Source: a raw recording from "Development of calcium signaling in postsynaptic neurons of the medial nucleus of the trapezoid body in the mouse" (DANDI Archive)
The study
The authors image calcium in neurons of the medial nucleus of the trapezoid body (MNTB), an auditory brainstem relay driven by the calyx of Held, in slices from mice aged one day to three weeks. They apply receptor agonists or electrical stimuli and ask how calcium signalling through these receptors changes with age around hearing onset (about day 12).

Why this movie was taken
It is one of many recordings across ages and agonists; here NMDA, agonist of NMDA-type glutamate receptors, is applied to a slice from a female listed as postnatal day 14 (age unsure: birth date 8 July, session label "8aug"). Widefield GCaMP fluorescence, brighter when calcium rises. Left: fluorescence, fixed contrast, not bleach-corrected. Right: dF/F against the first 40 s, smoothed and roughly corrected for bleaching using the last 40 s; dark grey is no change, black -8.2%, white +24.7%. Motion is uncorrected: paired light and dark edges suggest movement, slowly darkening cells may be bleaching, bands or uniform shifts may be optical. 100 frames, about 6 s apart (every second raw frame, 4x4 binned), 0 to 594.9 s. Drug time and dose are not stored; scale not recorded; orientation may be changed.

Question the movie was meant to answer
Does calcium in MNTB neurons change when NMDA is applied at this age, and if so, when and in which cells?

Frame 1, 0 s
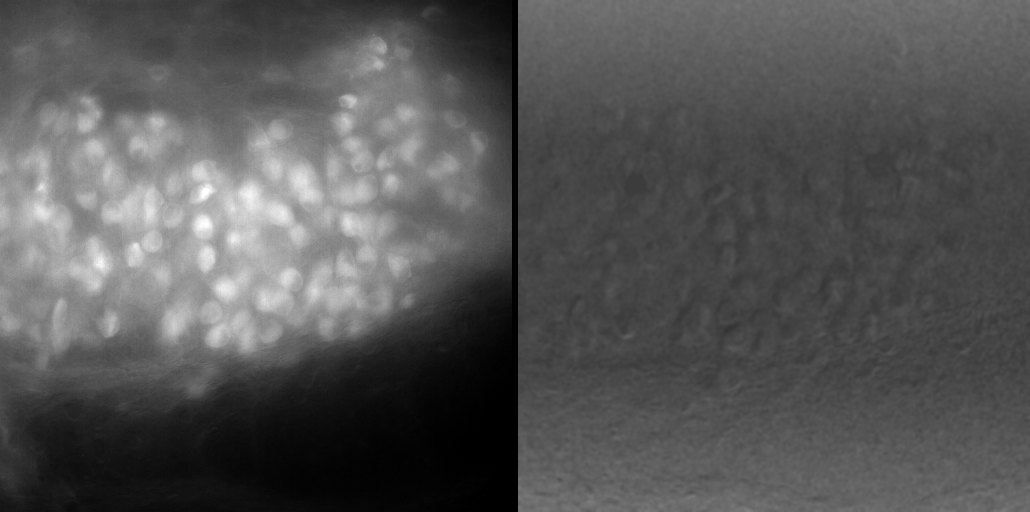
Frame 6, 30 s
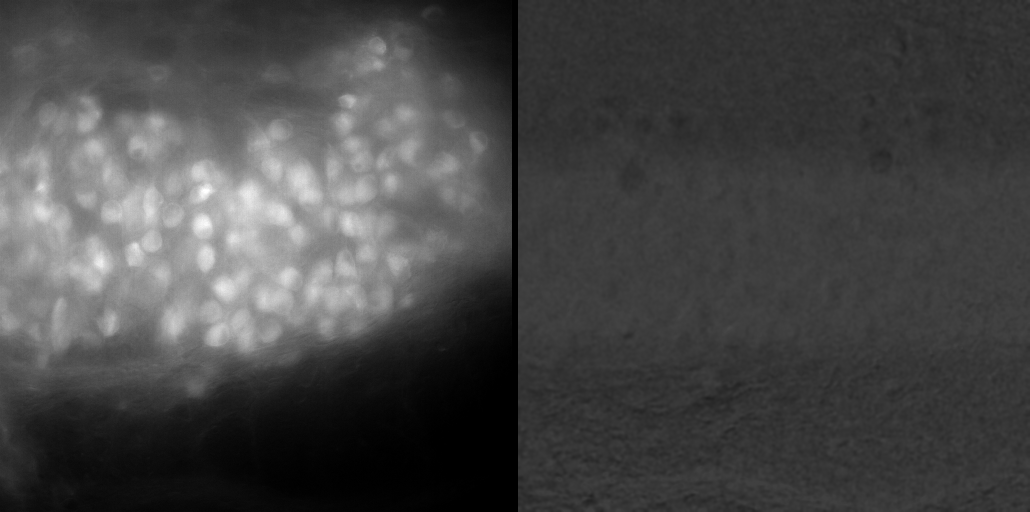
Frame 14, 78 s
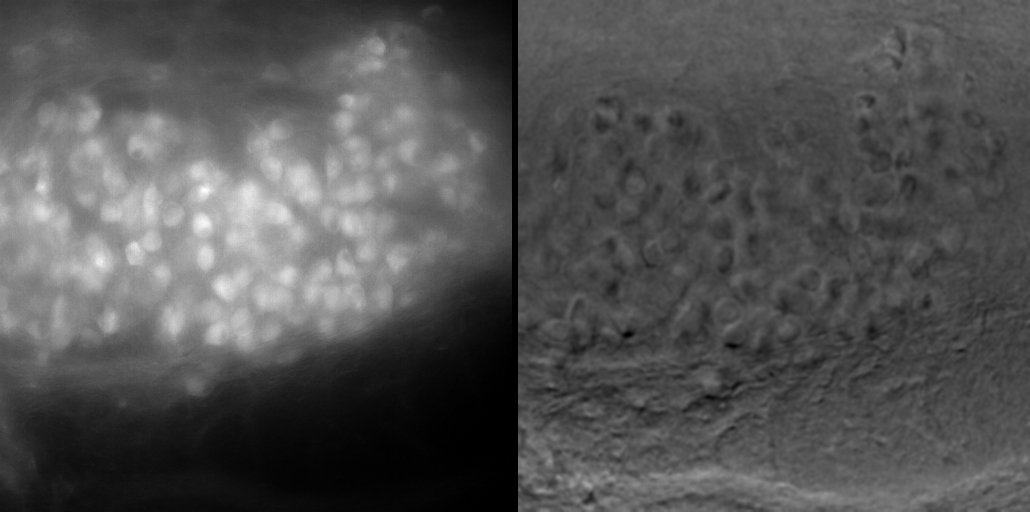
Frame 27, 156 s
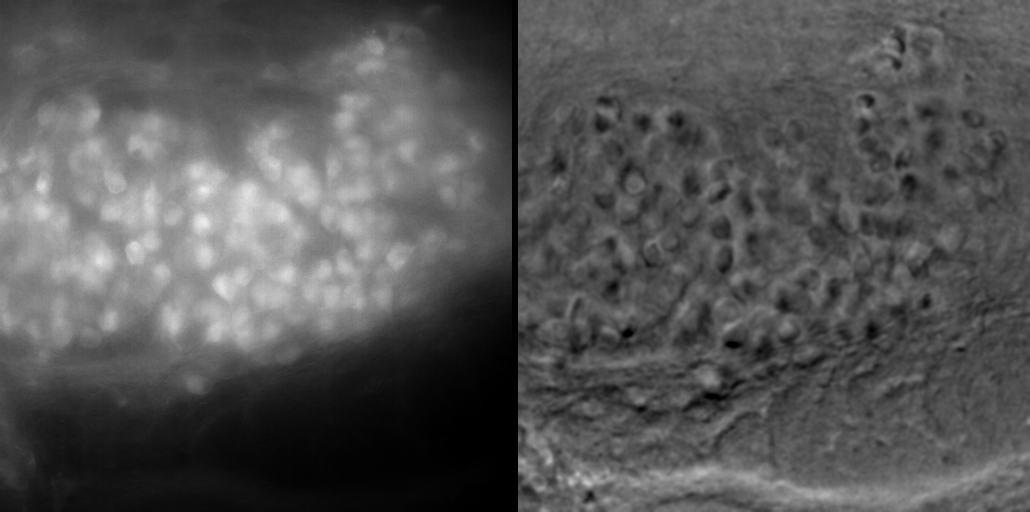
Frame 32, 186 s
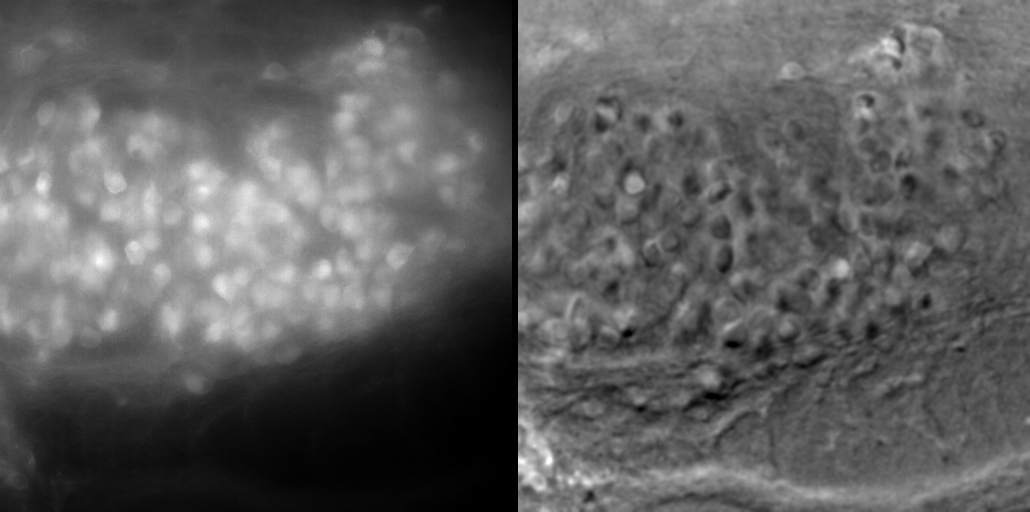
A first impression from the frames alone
A pacing neuron's next expected pulse coincides with the population response and does not end. Seen: this soma brightens by 2-3% at about 6, 42, 72, 102 and 138 s beside level neighbours, so its intervals are about 30-36 s. The next pulse would fall at about 168-174 s, when it rises again, keeps filling to 186 s and becomes one of the first responders. Inference: its early response may be a scheduled spontaneous event turned into a sustained one, because ongoing depolarization relieves magnesium block just as NMDA arrives. Such slow pacing in one cell is not explained by the background. The cause could be burst firing, store release or rhythmic calyx input. Coincidence with arrival of the drug is possible, since only five pulses are available.

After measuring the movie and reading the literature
One neuron pulses regularly before the drug arrives
In a mouse hearing-relay slice, one neuron among about 120 showed five regular calcium pulses about 33 seconds apart. A sixth came on time as the drug response began, grew larger, and ended within about 18 seconds, so the match in timing may well be chance.

One of 119 somata in this MNTB slice was pulsing before any drug effect. The causal tests that would explain it (spike or glutamate block, store depletion, full-rate imaging) cannot be run on this file, so only the behaviour is established.

After registration and division by surrounding neuropil, the soma jumps 2.5-3.4% within one frame at 6, 42, 72, 102 and 138 s, stays up 18-24 s and steps down. Noise in other somata is 0.24% per frame. The pulse fills one soma; motion and field brightness do not share its rhythm. The touching ROI does, weakly, probably through spread light.

The timing is regular but under-sampled. Poisson events would rarely be so even (P=0.002), yet events with a 24-s dead time would be (P=0.13). Decimation matters too: this copy drops every second frame, and a 5.1-s burster would alias to the same waveform. Averaging within the soma could not create the pulses, but the excerpting could have created the period.

A sixth pulse begins at 174 s with an ordinary step of 2.85%. At 180 and 186 s it exceeds a normal pulse while NMDA reaches the field. It then ends: at 192 s the soma loses 3.5-5.6% against its surround for every ring tried, and its raw brightness falls while the median cell rises. The later rise follows the blur of the whole nucleus. After 240 s no pacing at full size is detectable, although pulses a quarter as large would be missed and the cell still shows steps near 460 s.

The coincidence is weak evidence for a link: an independent drug arrival shares the frame 18% of the time and is within one frame 55%. One quiet cell of 108 steps up equally early. Evidence the other way exists: (270,324), with a baseline event, responds first and falls at 192 s too, and baseline activity correlates weakly with early response here and in the P7 slice. That correlation fades without the two key cells (p=0.11), is absent in two movies and opposite in one. Mg-block relief is possible, not supported.

None of 484 somata in five other movies paces. The source paper averages 8-12 cells and reports no baseline pulses. Slow bursts of 8.5-35 s in cortical layer 6b and 18-s calcium events in striatum show the kind is known. What remains new is one MNTB cell in one slice; two likely MNTB precedents could not be opened.

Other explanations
1) Focus, drift or light artefact: 2%. Against: soma-filling pulse, no motion or field correlation.
2) Aliasing of a faster rhythm: about 25-30%. This copy keeps one frame in two (6 s) of 100-ms exposures. A 5.09-s burster with 2.8-s bursts fits (r=0.905) as well as an 18-s plateau every 33 s (r=0.901); a spike-like decay fits less well (r=0.77). The omitted 3-s frames would decide: a 5.09-s rhythm would make alternate frames jump.
3) Scheduled pulse made sustained by relief of Mg block (first reader): about 10%. For: Mg 1.3 mM was present; (270,324), active at baseline, is first; in all main-movie cells activity correlates with early rise (rho 0.18, p=0.045) and earlier onset (rho -0.28, p=0.005); in rec_16244295 (P7) rho is 0.25, p=0.004, onset rho -0.23, p=0.04, and its most active cell is early. Against: the pulse ended; quiet (262,100) steps at 174 s; (158,368) and (163,353), which may be one cell, are not early (percentiles 0.35, 0.31); without the target and (269,326) the main-movie rho is 0.14, p=0.11; rec_16244262 0.15 (p=0.16), rec_16244120 -0.02, rec_16244121 -0.26 (p=0.04, opposite).
4) Irregular events with a long dead time: 10-15%.
5) Damaged cell, or a shared input with (270,324) at 186-192 s: not excluded.
6) Non-neuronal cell: unlikely given GlyT2-driven expression and soma size; untested.

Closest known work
Nearest opened: PMC4908144, intrinsic slow-bursting cortical layer 6b neurons; 2 of 11 regular cells had 8.5-35 s bursts at 0.01-0.03 Hz, matching period and duration. Differs: cortex, electrical recording.
PMC3893197 (opened): spontaneous slow Ca oscillations in striatal cells in slices, median event 18 s, not blocked by TTX or CNQX/AP5, store- and mGluR5-dependent. Differs: region, varied patterns, multicellular synchrony.
PMC2637539 (opened): ~0.03 Hz firing oscillation in thalamic slices; agonist-induced population phenomenon.
PMC13679670 (opened): same study; no baseline pulses reported.
PMC5990604 (abstract only): spontaneous firing in a subset of prehearing cochlear nucleus neurons.
Not openable: Wang et al. 2023 (Hear Res 435:108822) and Peng et al. 2020 (J Neurosci 40:7027), known only from the source's reference list; by title they concern mGluR-driven glutamate release in MNTB and are the likeliest precedents.
Left as new: only that one MNTB neuron does it without added agonist, in one slice.

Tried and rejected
A first ROI snapped to the neighbouring soma (173,107); corrected to (182,116). An onset test on raw soma fluorescence called most cells early because out-of-focus rise leaks into every ROI; replaced by the soma/ring ratio. The onset detector in a check returned nothing for the target, whose own pulses inflate the threshold, so early rise was used. Baseline activity as a general predictor of early response: inconsistent over 5 movies. 'Pacing is silenced' narrowed to 'no large pacing detectable' because late frame-to-frame variance stays high. PMC10337086 was opened by a wrong id and is irrelevant.

